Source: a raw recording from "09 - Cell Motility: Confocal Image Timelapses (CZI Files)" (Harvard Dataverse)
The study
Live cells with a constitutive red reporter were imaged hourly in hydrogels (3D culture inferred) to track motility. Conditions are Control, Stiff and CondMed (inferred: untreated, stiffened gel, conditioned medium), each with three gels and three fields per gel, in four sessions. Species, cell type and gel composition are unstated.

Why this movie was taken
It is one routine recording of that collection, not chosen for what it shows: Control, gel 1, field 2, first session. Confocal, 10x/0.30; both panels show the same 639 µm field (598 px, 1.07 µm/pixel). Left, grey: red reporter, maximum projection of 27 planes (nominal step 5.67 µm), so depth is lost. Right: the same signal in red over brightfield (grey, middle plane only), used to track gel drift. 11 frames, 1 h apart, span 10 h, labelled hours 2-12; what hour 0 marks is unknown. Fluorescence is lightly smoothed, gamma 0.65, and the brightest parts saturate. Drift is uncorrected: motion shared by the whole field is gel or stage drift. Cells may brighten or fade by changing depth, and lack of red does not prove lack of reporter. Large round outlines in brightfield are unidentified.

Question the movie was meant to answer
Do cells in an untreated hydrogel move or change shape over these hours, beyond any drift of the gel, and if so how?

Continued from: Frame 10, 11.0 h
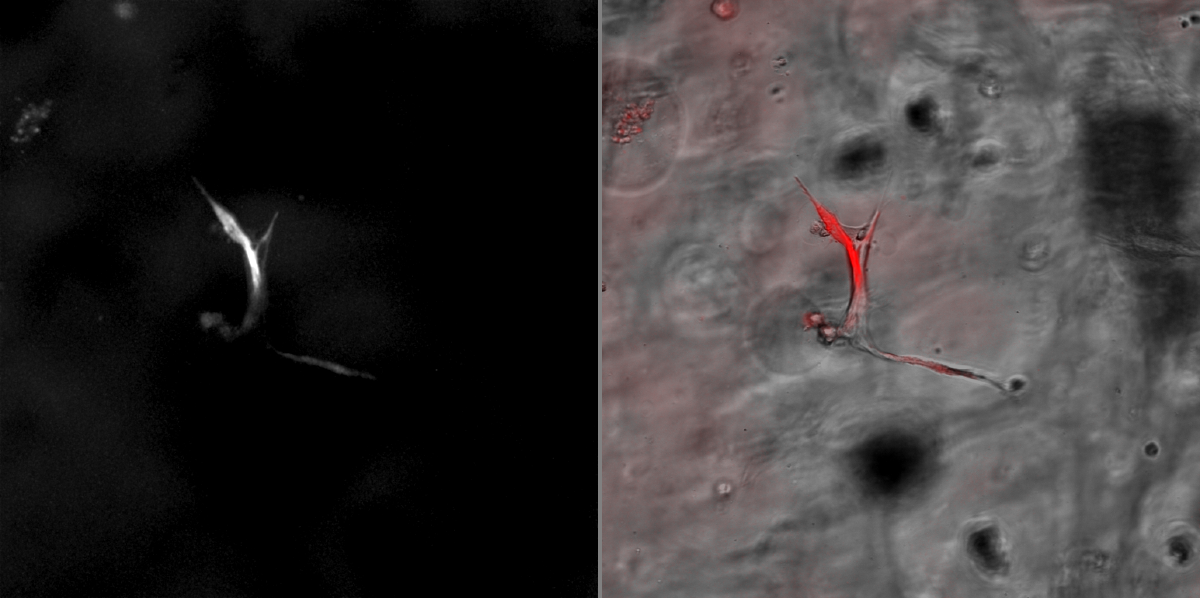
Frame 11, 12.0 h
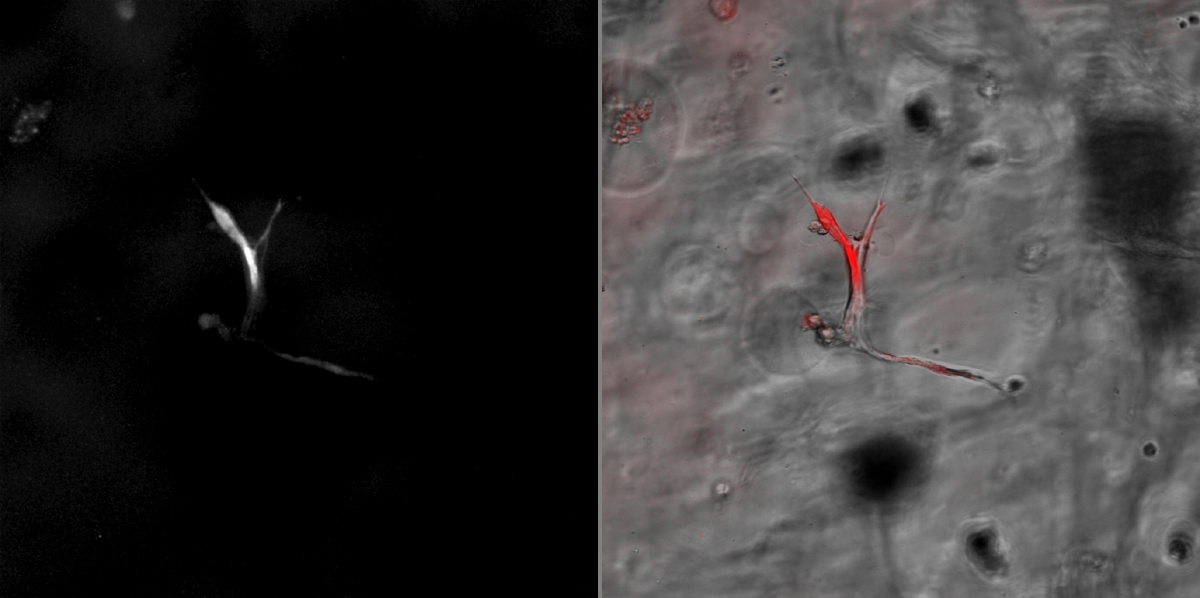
The bright cell is emptying its rear and keeping its contents in the upper arm. Its lower end, already fading at 11 h, loses nearly half its remaining reporter, and the centre of reporter shifts about 4 µm forward. General dimming contributes, but the rear is also far dimmer than at 10 h, when haze was similarly low, and the thick arm is not. The spike keeps its end point, but its taper has thinned to a thread, leaving a blunt shoulder roughly 30-35 µm behind the knob. In the adjoining fine process, reporter instead reaches about 14 µm further and ends in a small bead, along a strand already faintly visible in brightfield, so the 10 h withdrawal has largely reversed. Tilting in depth remains possible. The bridge between the arms is gone while its small dark body stays in the fork, so the tensed link may have collapsed. At the lower end, the curved band has faded again.

The slender cell only follows the 2 µm drift. Over ten hours the spread cells mainly reshape; only the bright cell moves its contents, by roughly 20 µm toward its upper end, while its brightest mid-shaft stays within a few micrometres. That resembles a slow, unfinished migration step more than travel.

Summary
Cells in a 3D gel move only when protrusion, grip and contraction combine to carry the body forward. Here the brightest cell made a slow, incomplete step. From 2 to 7 h its upper end formed and reshaped short fingers, and a flank branch shrank away from 6 h. At 8 h one spike dominated, filling a thread already visible at 2 h, and by 11 h reporter reached 35-45 µm beyond the 7 h end. The thick arm followed, and the rear began to empty at 11-12 h. The centre of reporter thus shifted about 20 µm forward, roughly 2 µm per hour, while the brightest mid-shaft stayed nearly still. The adjoining fine process gained reporter at its fork at 3 h, shortened at 10 h and largely refilled by 12 h.

The slender cell kept its swelling in place; its strand toward the bright cell filled at 3-4 h and emptied at 5 h. The non-reporting edge cell changed its margin and small processes, but its body stayed within about 3 µm and merely lost contrast. A rounded body near the lower corner seemed to wander from 4 to 9 h. Actin growth, adhesion and contraction are inferred, not imaged.

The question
Partly answered. Spread cells changed shape beyond drift. One also moved its contents forward, but no spread cell clearly carried its whole body away. The gel drifted out and nearly back, within about 1 µm, so 2 h and 12 h compare directly. The 7, 8, 11 and 12 h frames show the spike best; 9, 10 and 12 h show the fine process shortening and refilling. The rounded body may have moved 20-40 µm between hours, but its identity is uncertain and passive drift in fluid could suffice. Background haze rose until 9 h and fell at 10 and 12 h, as it did in other control fields, so faint changes at those hours need care. One field, lost depth, an unseen nucleus and few reporting cells prevent a general verdict. In other 3D matrices, too, fibroblasts were on average slow, elongated and poorly polarised [PMC6863396].

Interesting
First, the spike fills a thread whose dark knob keeps its place from start to finish. The cell may be refilling an old protrusion or retraction fibre, or following a strand of matrix. Daughter cells after division are known to respread along retraction fibres [PMC7614879]. In another field of the same gel, a spread cell drains one long arm and leaves a strand visible in brightfield. Confidence is good that the path came first, low on what it is; a membrane dye with matrix imaging every few minutes would tell.

Second, the two upper arms partly alternate: the fine process shortened as the spike filled, then regained reporter as the spike thinned. They may compete for cytoplasm or actin. Confidence is low, given one cell and possible tilting. Volumetric imaging of actin and a volume marker, or laser-cutting one arm, would test it.

Third, the granular reporter-positive cluster stays inside its round outline for all ten hours. It could be a dead cell's fragments held in a gel cavity, or reporter in vesicles of a living cell. Confidence is low; viability, caspase and membrane stains would tell.

